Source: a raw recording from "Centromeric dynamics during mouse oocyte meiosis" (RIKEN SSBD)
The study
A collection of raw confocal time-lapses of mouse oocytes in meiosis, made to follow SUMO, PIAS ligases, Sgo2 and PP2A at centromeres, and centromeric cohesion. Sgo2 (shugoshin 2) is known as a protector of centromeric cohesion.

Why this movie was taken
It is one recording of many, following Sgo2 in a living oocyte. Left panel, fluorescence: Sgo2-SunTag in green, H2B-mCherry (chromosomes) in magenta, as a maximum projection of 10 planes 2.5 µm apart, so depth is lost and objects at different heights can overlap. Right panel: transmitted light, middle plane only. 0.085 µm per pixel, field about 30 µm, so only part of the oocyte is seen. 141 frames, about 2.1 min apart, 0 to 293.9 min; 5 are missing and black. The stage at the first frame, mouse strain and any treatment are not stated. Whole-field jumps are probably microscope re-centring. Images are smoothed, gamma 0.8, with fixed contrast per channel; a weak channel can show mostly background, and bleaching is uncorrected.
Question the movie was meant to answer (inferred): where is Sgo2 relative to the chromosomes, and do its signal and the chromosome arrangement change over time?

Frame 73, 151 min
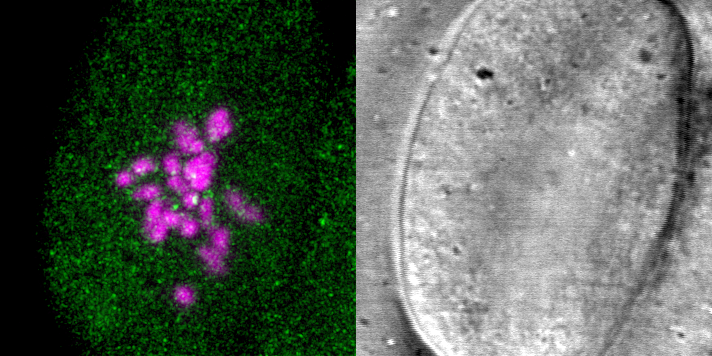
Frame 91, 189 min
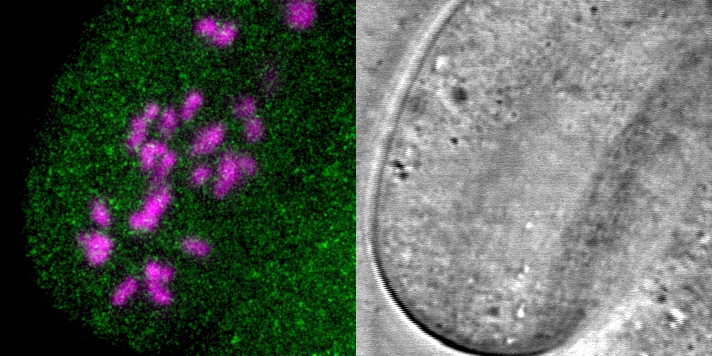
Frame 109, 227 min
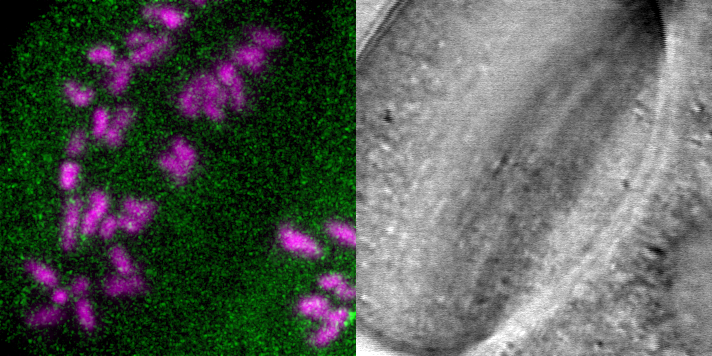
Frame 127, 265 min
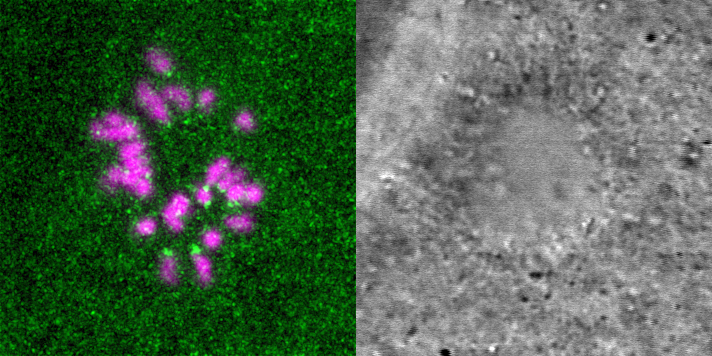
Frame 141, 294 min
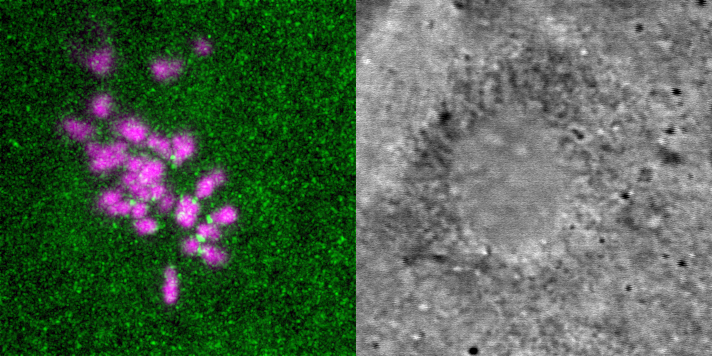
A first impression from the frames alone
Sgo2 foci drop within one frame in the lobe, and more than twenty slim bodies follow, possibly from loss of sister cohesion. Seen: foci are still present at 187 min and almost gone at 189 min. A chromatin chain parts by 189 min, and about 25-30 bodies, many of them slim rods, can be separated at 202-214 min. Foci recur briefly around 208 min. Known: Sgo2 with PP2A protects centromeric cohesin from separase. Inference: either cohesion fails gradually in a body poor in Sgo2, or the lobe undergoes its own anaphase-like release, since Sgo2 also fell within one interval at the first division. Depth, splayed arms and bleaching limit the count.

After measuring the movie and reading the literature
Polar body chromosomes scatter as protector signal fades
In the small cell cast off at one mouse egg's first division, the protein that protects chromosome pairing came back, faded unevenly over more than an hour, and the chromosomes drifted apart, but the film cannot tell whether the paired halves came unglued.

The tests that would decide this, paired centromere markers, a 3D count and a separase or Rec8 readout, cannot be run on these projections. What follows is limited by that.

The structure called a lobe is, by inference, the first polar body: homologues part at frames 14-16 and one set ends in a separate rounded cell. Sgo2 foci are then absent, return around frames 56-58, and fall unevenly over more than an hour.

The first reader saw them vanish between 187 and 189 min. There is a fall: the excess over cytoplasmic noise is about 8 at frames 85-90 and 2-3 at frames 91-97, with steady polar-body cytoplasm. But it had already dropped from about 13. Against a linear decline the step is not exceptional (scan p 0.63-0.77), although that test has low power. The same measurement does find the abrupt anaphase I loss. Weak foci flicker afterwards, and the low-threshold excess returns to 6.0 with SD 5.0 at frames 108-111. Sparse planes, 2.5 µm apart, could produce part of this.

More than twenty bodies are separable: segments rise from 16 to 31. H2B per isolated body stays near 190-220 while this happens, against about 240-260 for oocyte dyads in the same movie, and widths match. That speaks against general splitting, but no known single chromatids calibrated the test. The L24 oocyte, with foci, gives 20-31 segments by the same method, so open-armed dyads may suffice. Against my reading, this movie's oocyte gives only 20-22.5, and polar-body H2B per segment is about 0.77 of the oocyte's. A minority of split dyads remains possible.

Order is also mixed. Spreading is under way by frame 87, before the proposed trigger, yet foci had begun to fade before spreading, so slow loss of protection is not excluded. In L18 the polar body regains foci, extends, then loses foci at constant spread without breaking into separate bodies. Loss is thus not sufficient for scatter. That loss is fairly quick and was not tested for a step. Published imaging reports Sgol2 still around kinetochores as sisters separate in anaphase II (PMC8013787), so its disappearance would not by itself mark release.

Reload and loss of Sgo2 foci were measured in 2 of 4 polar bodies, seen by eye in one more and hardly present in the fourth; loss with wide scatter occurred in 1 of 4. Causation and cohesion loss are untested. Loss and re-recruitment in the oocyte are published (PMC12436617); the polar-body course was not found in ten searches, and the source paper could not be identified.

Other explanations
1. Gradual loss of sister cohesion, some dyads split. For: the count and H2B-per-segment figures above; long rods; a rod parting from a cluster at frames 90-91; the foci had fallen from about 13 to 9 before the spread rose after frame 81, so slow loss of protection could precede dispersal. Against: no halving of H2B per isolated body; the cluster may hold two dyads; open-armed dyads over-segment. About 25%.
2. Abrupt anaphase-II-like release at frame 91. For: visible fall with steady cytoplasm; the L18 loss is also fairly quick (9.1 to 1.6 between adjacent blocks) and was not tested for a step. Against: not distinguishable from linear decline here; spread already under way at frame 87; no synchronous splitting seen; PMC8013787 finds Sgol2 still around kinetochores as sisters separate. About 5%.
3. Sampling artefact: planes 2.5 µm apart miss small foci as chromosomes spread in depth. For: flicker, bright foci again at frames 97 and 100, fall coinciding with spread in L25, recovery of low-threshold excess to 6.0 at frames 108-111. Against: L18 loses foci at constant projected spread (6.0 to 6.1 µm), though depth is unknown there. Likely contributes; as main cause about 14%.
4. Bleaching. Against: steady polar-body cytoplasm, and the oocyte keeps 11.9 excess foci at frames 115-141. About 1%.

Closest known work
Nearest opened: PMC8013787 (passages read): live Sgol2 in mouse oocytes from GVBD to MII; Sgol2 lies between sister kinetochores at MII and persists around kinetochores at anaphase II onset. Same protein and cell type; the passages read do not follow the polar body. Left as new: reload and then loss of Sgo2 foci on polar-body chromosomes, measured in two polar bodies.
PMC12436617 (passages read): most Sgo2 is displaced at meiosis I exit and recruited again towards MII; in the oocyte.
PMC8629431 (passages read): SGOL2 and REC8 across the MI/MII transition; oocyte.
PMC9858517 (passages read): chromatid splitting and scatter after Rec8 degradation in MII eggs; similar-looking scatter, but cohesin was removed experimentally.
PMC9194678 (passages returned): nothing on Sgo2 or polar-body chromosomes.
PMC5612927, PMC5454377 (abstracts only): Sgo2 protection in meiosis I; premature sister separation in aged MII eggs.

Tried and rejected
A first foci count included the oocyte corner; replaced by a polar-body-only count. Raw H2B peak counts (up to about 50) were rejected because they also split dyads. Body sizes from display values were replaced by gamma-inverted integrated H2B. Anaphase I was rejected as a size standard (6 isolated bodies), L1 oocyte too (about a third of chromatin pixels saturated). Chromosomes were not tracked: depth is projected and frame 93 is missing. Corrected on re-reading: I had written that L18 spread grows little; it grows from 3.6 to 6.0 µm before the loss and is flat through it. A maximum projection is not a true sum: polar-body total H2B rises from about 5000 to 7600 as overlap resolves, so integrated values are only a guide.

